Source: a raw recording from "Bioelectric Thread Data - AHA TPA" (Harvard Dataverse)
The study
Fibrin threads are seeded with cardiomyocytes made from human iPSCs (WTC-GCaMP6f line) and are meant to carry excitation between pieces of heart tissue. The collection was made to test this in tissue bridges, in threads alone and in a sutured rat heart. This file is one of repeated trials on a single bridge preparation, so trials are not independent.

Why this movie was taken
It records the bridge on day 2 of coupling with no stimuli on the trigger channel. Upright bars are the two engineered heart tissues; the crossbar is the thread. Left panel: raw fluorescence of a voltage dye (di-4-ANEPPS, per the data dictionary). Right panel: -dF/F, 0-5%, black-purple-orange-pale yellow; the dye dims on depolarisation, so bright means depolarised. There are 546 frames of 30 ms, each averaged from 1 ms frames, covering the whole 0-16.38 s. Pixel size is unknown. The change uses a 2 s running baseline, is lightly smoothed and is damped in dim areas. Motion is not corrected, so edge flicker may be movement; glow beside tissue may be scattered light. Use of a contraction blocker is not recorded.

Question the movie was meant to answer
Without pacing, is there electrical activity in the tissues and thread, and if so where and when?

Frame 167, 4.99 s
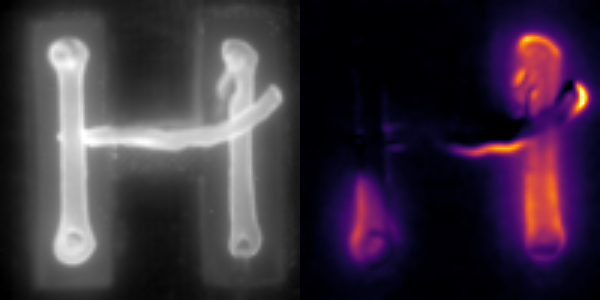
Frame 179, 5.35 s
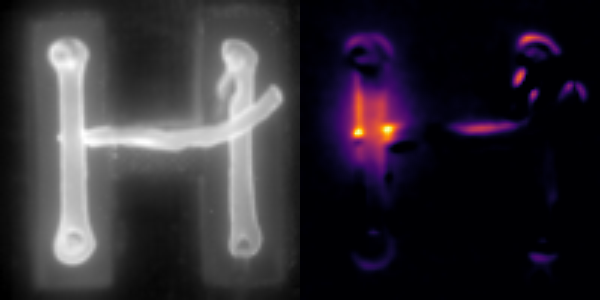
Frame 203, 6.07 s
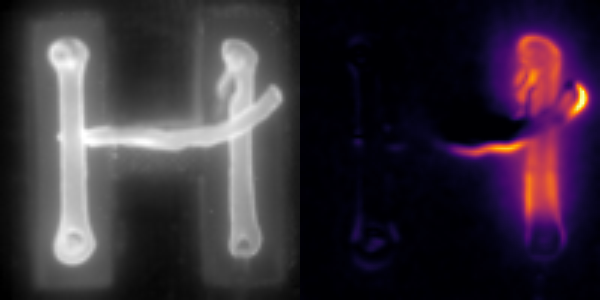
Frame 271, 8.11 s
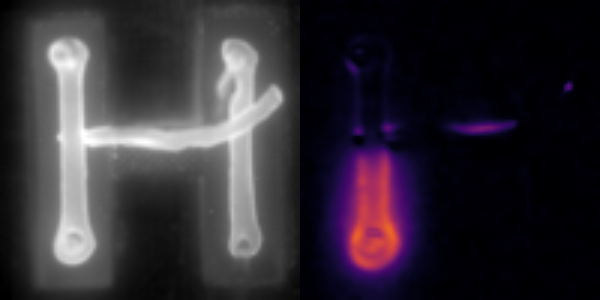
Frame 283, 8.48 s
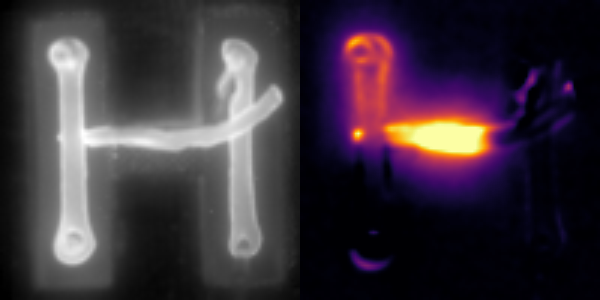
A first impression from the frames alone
Couplets: two lower-shaft beats are each followed at about 0.9 s by one extra beat from the same outer flank. Seen: beats at about 4.0 and 8.0 s are followed by extra beats at about 4.9 and 8.9 s, both starting narrowly on the outer flank just above the lower end (4.99 and 8.87 s). The next lower-shaft beat (about 12.7 s) has no partner, nor has the first beat from mid-shaft. The similar interval and shared flank suggest the extra beat depends on the beat before it. Inference: triggered activity, or one circuit in the lower end, where tissue surrounds a post-like hole and so offers an anatomical loop. Nothing here separates the two.

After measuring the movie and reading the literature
Some spontaneous heart-tissue beats come in pairs
In one preparation of lab-grown human heart tissue, 5 of 9 spontaneous beats arising low in the left strip were followed within 1.3 seconds by an extra beat from nearby on its outer edge, after a visible silent gap; the cause is untested.

What could not be tested comes first: no 1 ms frames, calcium signal, drug or strain data were available, so the cause of the extra beats is inference.

The couplets are real. The left tissue has several natural pacemaker sites. In 035, two of three lower-shaft beats are followed by an extra beat, after 0.84 and 0.88 s; the third is not. All extras conduct through thread and right tissue.

Across four unpaced movies of this one preparation, an outer-flank beat came next after 6 of 9 lower-shaft primaries and 0 of 16 other beats; within 1.3 s, 5 of 9 against 0 of 16. Within-movie shuffling gives p = 0.003 for the latter, descriptive only, since categories followed looking. Against a tight rule: 033 has none, coupling spans 0.82-1.96 s, one flank beat starts higher, and one spreads in an intermediate way. The reader's "similar interval" holds in 034 and 035 only. Pacing the other tissue at 1 Hz gave no extra beats in 055.

Re-entry around the post is disfavoured. A loop that small should take about 0.3 s at the measured speed (estimate), and lower-half upstrokes stop for 0.6-0.7 s between beats. At the most sensitive threshold the gap slightly exceeds resting noise in places, so weak or deep conduction survives as a rival. Return through the thread is contradicted by its direction. Contraction feedback survives weakly: the right tissue fires at about the couplet delay, but also after many beats with no extra. I favour a focal source firing twice, at about 75%. Automaticity and triggered activity are not separated, and no afterdepolarisation is visible.

Primaries and the 035 extras share their earliest pixels, yet primaries cover the shaft width in about 25 ms and extras in 110-120 ms. Premature firing fits 034 and 035 but not the 1.96 s beat in 032.

Could processing make this? The running baseline and display floor cannot: raw fluorescence gives the same onsets. The 30 ms averaging matters: the primaries' width-crossing is below one frame and unresolved; the extras' crossing spans about four and is resolved. Smoothing and scatter blur start sites. The 16 s excerpts leave the last beat of each movie without a known successor; these were excluded. Motion is uncorrected, which limits the diastolic baseline most.

The record does not report this. The nearest opened paper, PMC9541716, already shows shifting origins with short-interval beats staying near the last site. New here is only an origin-specific couplet in one human 3D preparation.

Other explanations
1. Re-entry around the lower post hole, about 8%. Against: at 10 ms/px a loop of roughly 30 px (my estimate; ring box 13 x 14 px) takes about 0.3 s, not 0.82-1.96 s; lower-half upstrokes stop for 0.6-0.7 s; the flank leads and the ring follows (ringL +0.07, ringR +0.16 s). For: weak activity at the 0.15 %/frame level and hidden slow intramural conduction are not excluded. The deciding test, 1 ms maps, could not be run.
2. Echo through the thread, about 1%. Thread conduction is left to right in all couplets; 033 shows a real right-to-left beat at about 2.4-3.2 s, so it would be seen.
3. Mechano-electrical feedback, about 9%. For: right lower shaft activates at +0.77-0.85 s after 034/035 primaries, close to the couplings. Against: a similar delay (0.72-0.86 s) follows many beats with no extra, the 034 10.68 extra slightly precedes it, and 1.20 and 1.96 s do not fit. Blocker use is unrecorded and no strain was measured.
4. Independent second pacemaker or chance pairing, about 6%. Against: 5 of 9 vs 0 of 16 within 1.3 s. For: variable coupling, displaced site, few events.
5. Motion, scatter or processing, about 1%: raw and processed panels agree and beats conduct.

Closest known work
Nearest: PMC9541716 (opened, passages): murine cardiomyocyte cultures whose beat origin changes abruptly; shorter inter-beat intervals go with smaller changes of activation pattern, and blebbistatin reduces origin changes. Same: multi-site pacemaking, short-interval beats arising near the previous site. Differs: murine monolayers. Left as new: only the description, in one human 3D preparation, of short couplets confined to one of several origins, with a different initial spread.
PMC8920264 (opened, passages): pacemaker relocation between beats in stem-cell cardiomyocyte monolayers; 2D, no couplets in passages read.
PMC4160570 (opened, passages): rat EHT bursts and pauses at baseline, drug-induced aftercontractions blocked by RyR2/NCX inhibitors; 4.4-4.6 Hz bursts, no origin mapping in passages read.
PMC13710728 (opened, passages): human EHT optical mapping; EAD-triggered beats and rotors near heads, drug-induced.
PMC7070090 (opened, passages): hiPSC-CM tissue rings with continuous 2-4 Hz re-entry without long rests; our pairs have silence.
PMC12900431 (search abstract only): phase resetting in hiPSC-CM spheroids.

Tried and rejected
First activation maps used too wide a window and merged some extras with their primaries; redone with tight windows and on raw data. Negative or near-zero right-thread delays in a check are carry-over from the preceding beat and were ignored. A flank ramp before extras looked like an afterdepolarisation but is equal after the unpaired beat. A fixed 0.9 s coupling across trials was rejected. A count of 0/14 was corrected to 0/16. My first draft said 5 of 6 extras share the primary's site and stressed complete silence; narrowed to 4 of 6 with a clear narrow start there, and to silence above a stated threshold.

